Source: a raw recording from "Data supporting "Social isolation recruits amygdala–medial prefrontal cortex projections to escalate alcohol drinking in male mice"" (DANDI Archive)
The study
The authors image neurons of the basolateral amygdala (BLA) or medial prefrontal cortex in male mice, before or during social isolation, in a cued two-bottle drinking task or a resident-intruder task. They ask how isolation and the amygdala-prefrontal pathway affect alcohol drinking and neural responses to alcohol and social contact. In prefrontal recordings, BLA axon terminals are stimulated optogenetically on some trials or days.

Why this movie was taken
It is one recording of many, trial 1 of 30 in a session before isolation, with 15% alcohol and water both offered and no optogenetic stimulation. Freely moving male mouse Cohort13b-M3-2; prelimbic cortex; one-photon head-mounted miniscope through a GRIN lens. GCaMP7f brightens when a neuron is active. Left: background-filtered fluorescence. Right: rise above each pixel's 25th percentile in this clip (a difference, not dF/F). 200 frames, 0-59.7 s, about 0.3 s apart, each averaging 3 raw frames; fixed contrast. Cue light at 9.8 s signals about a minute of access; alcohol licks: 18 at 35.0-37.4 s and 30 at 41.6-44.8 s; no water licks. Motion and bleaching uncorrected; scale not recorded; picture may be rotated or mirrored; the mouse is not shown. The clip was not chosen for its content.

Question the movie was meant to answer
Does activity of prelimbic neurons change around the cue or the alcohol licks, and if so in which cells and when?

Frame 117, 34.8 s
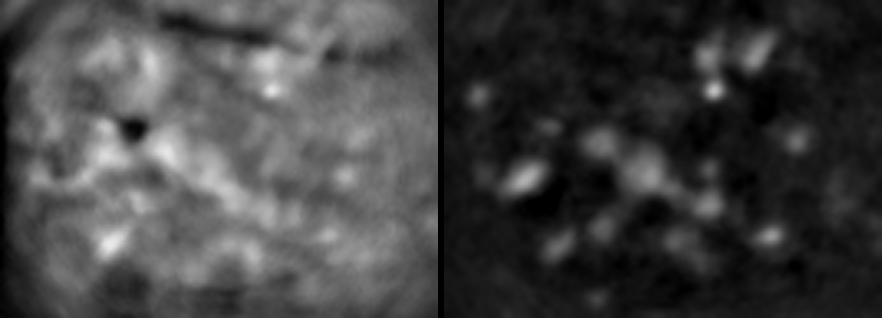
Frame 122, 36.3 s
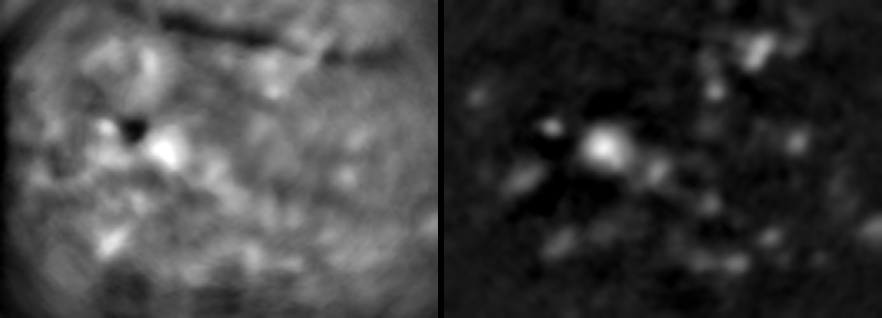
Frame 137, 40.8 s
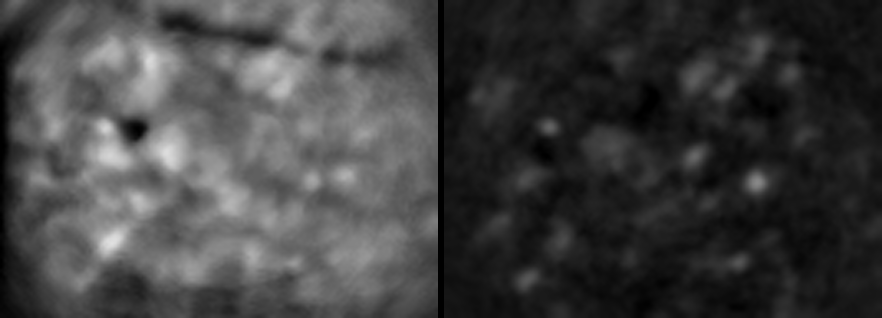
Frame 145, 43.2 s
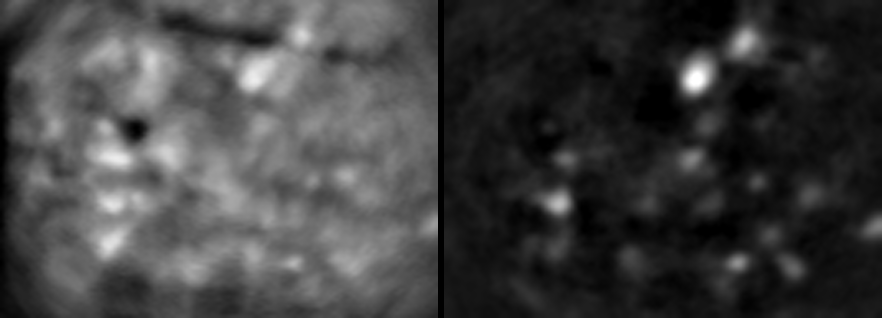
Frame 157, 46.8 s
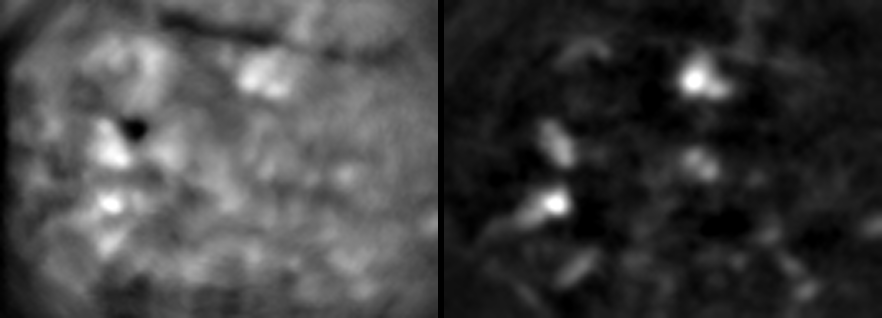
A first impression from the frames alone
A rim source rises just after lick onset in both bouts and falls after each. Seen: it brightens from about 35.4 s and 41.7 s, against first licks at 35.0 and 41.6 s, and fades after each bout. It is the only source noted with the same order in both bouts. Established: licking activates many medial prefrontal neurons in rats. Inference: it may follow tongue movement, spout contact or taste. It was picked out of many spots after the fact, and its place at the lens edge makes it sensitive to tilt or posture-linked brain movement.

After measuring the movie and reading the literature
One edge-of-view brain cell tracks two drinking bouts
In a one-minute recording from one mouse's prefrontal cortex, one of 117 bright spots, cut off by the picture edge, brightened around the start of both alcohol-drinking bouts and dimmed around their end; it is probably part of a neuron active around drinking, an already known kind of response.

First, what could not be tested: no other trial of this mouse, no water licks in the clip and no view of the animal. The cause of the signal is therefore open, and nothing here shows it is about alcohol.

What is seen is 1 of 117 detected sources, rising in 2 of 2 alcohol bouts, in one clip of one mouse. It sits against the right edge of the picture and is cut off by it. From about 102 units for most of the clip it climbs to about 136 in the first bout, drops to about 117, climbs to about 139 in the second and decays. Both bouts light the same patch (footprint correlation 0.97).

The edge position does not explain it. Registering the movie leaves the trace unchanged, motion was smaller during licking, lateral shift went opposite ways in the two bouts, and 78 other border discs averaged near zero. Left and right panels agree. Averaging three raw frames blurs the onset but cannot make a rise lasting seconds. A pure focus shift was not measured directly.

Chance is less likely than it first looks, though the source was chosen afterwards. No source in this field matched it when the lick times were slid round the clip, and the same two-bout rule never reached its score in five other movies with 259 sources. Against this, the number of sources stepping at either bout is at chance (p=0.18, 0.68), and this source also brightened at 2.4 s and about 46.8 s without licks.

The reader's wording needs narrowing. 'Just after lick onset' is unresolved: a calcium-shaped fit gives 35.0 s (34.33-35.23) and 41.4 s (41.35-41.65) for licks at 35.0 and 41.6 s. A simpler fit put the second onset earlier, but it ignored the decay from bout 1. Decline starts at the last lick in bout 1 and before it in bout 2. It is not the only such source: one on the vessel edge has the same order. A slow ramp before bout 1 has a different footprint and may be neighbouring light.

The best explanation, inferred, is part of one prelimbic neuron active around drinking episodes. Tongue movement, spout contact, taste, approach and posture all remain possible. Other animals showed no excess of lick-timed sources, but that test is weak.

This is ordinary. Rat recordings found 25.3% of medial prefrontal units modulated at lick-bout onset (PMC3622888), and the source paper counts alcohol-excited prefrontal neurons in group-housed mice (PMC13633117, Fig. 6d by caption). What remains is one example of a reported class. Lick-triggered averages over the other 29 trials, alcohol against water, would settle it.

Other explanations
1. Lateral motion or tilt at the edge. For: edge position. Against: registered trace unchanged, lower motion in licks, opposite dx in the two bouts, flat border discs. About 3%. A pure focus shift was not measured directly; it would have to spare all neighbours. 
2. Chance overlap in a spontaneously active field. For: 117 sources, post-hoc choice, non-lick events, single-bout counts at chance. Against: never matched under shifts in 6 movies. About 20%. 
3. Approach, posture or being at the spout. For: signal stays above baseline between bouts, possible early frame at 41.4 s. Against: clear re-rise at the second bout. Untested, no video. 
4. Taste or alcohol response. For: sustained during bouts, onset within error of the first lick, lick regressor fits best at +0.3 s lag though nearly as well at 0 (0.881 versus 0.873). Against: nothing decisive. Untested, no water licks. 
5. Neighbouring or out-of-focus light. For: truncated source; ramp and 46.8 s footprints differ (r=0.40, 0.36). Against for the bouts themselves: r=0.97.

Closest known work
Nearest opened: PMC3622888, rat medial prefrontal units: about 30% modulated by lick bouts, 25.3% at onset, 6.8% at offset; licking-modulated cells mostly in rostral prelimbic cortex. Same: prelimbic activity at lick bouts. Differs: rat, spikes, many trials, not alcohol. Left as new: nothing beyond one example cell in a mouse drinking alcohol. 
PMC13633117 and PMC10984017 (opened in part): same dataset, alcohol-excited prefrontal neurons averaged over bouts. 
PMC4375994 (abstract only): rostral prelimbic inactivation impairs licking for sucrose. 
PMC4620145 (abstract only): medial prefrontal activity modulated when rats start licking. 
PMC7932186 (abstract only): orbitofrontal activity in mice drinking alcohol; other area.

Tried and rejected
Motion: whole-field, local and vessel registration, gradient prediction. Rim-wide brightening: 78 edge discs and 3 neighbouring patches. Display: both panels agree, ROI maximum 155, no repeated frames. Bleaching: stable 10-27 s baseline. Averaging: 3 raw frames per picture blur onset by 0.1-0.3 s and could blur its order with the first lick, but cannot create a rise lasting seconds; the excerpt (1 of 30 trials) could make a chance match look regular. Band-pass filtering of the stored movie can change local level and shape; flat neighbours make it an unlikely source. 
Withdrawn: my first claim that onset precedes the lick in bout 2 by 0.2-0.5 s and so argues against taste; the calcium-shaped fit spans the first lick. Also withdrawn: treating the pre-bout ramp as this cell's (footprint r=0.40).

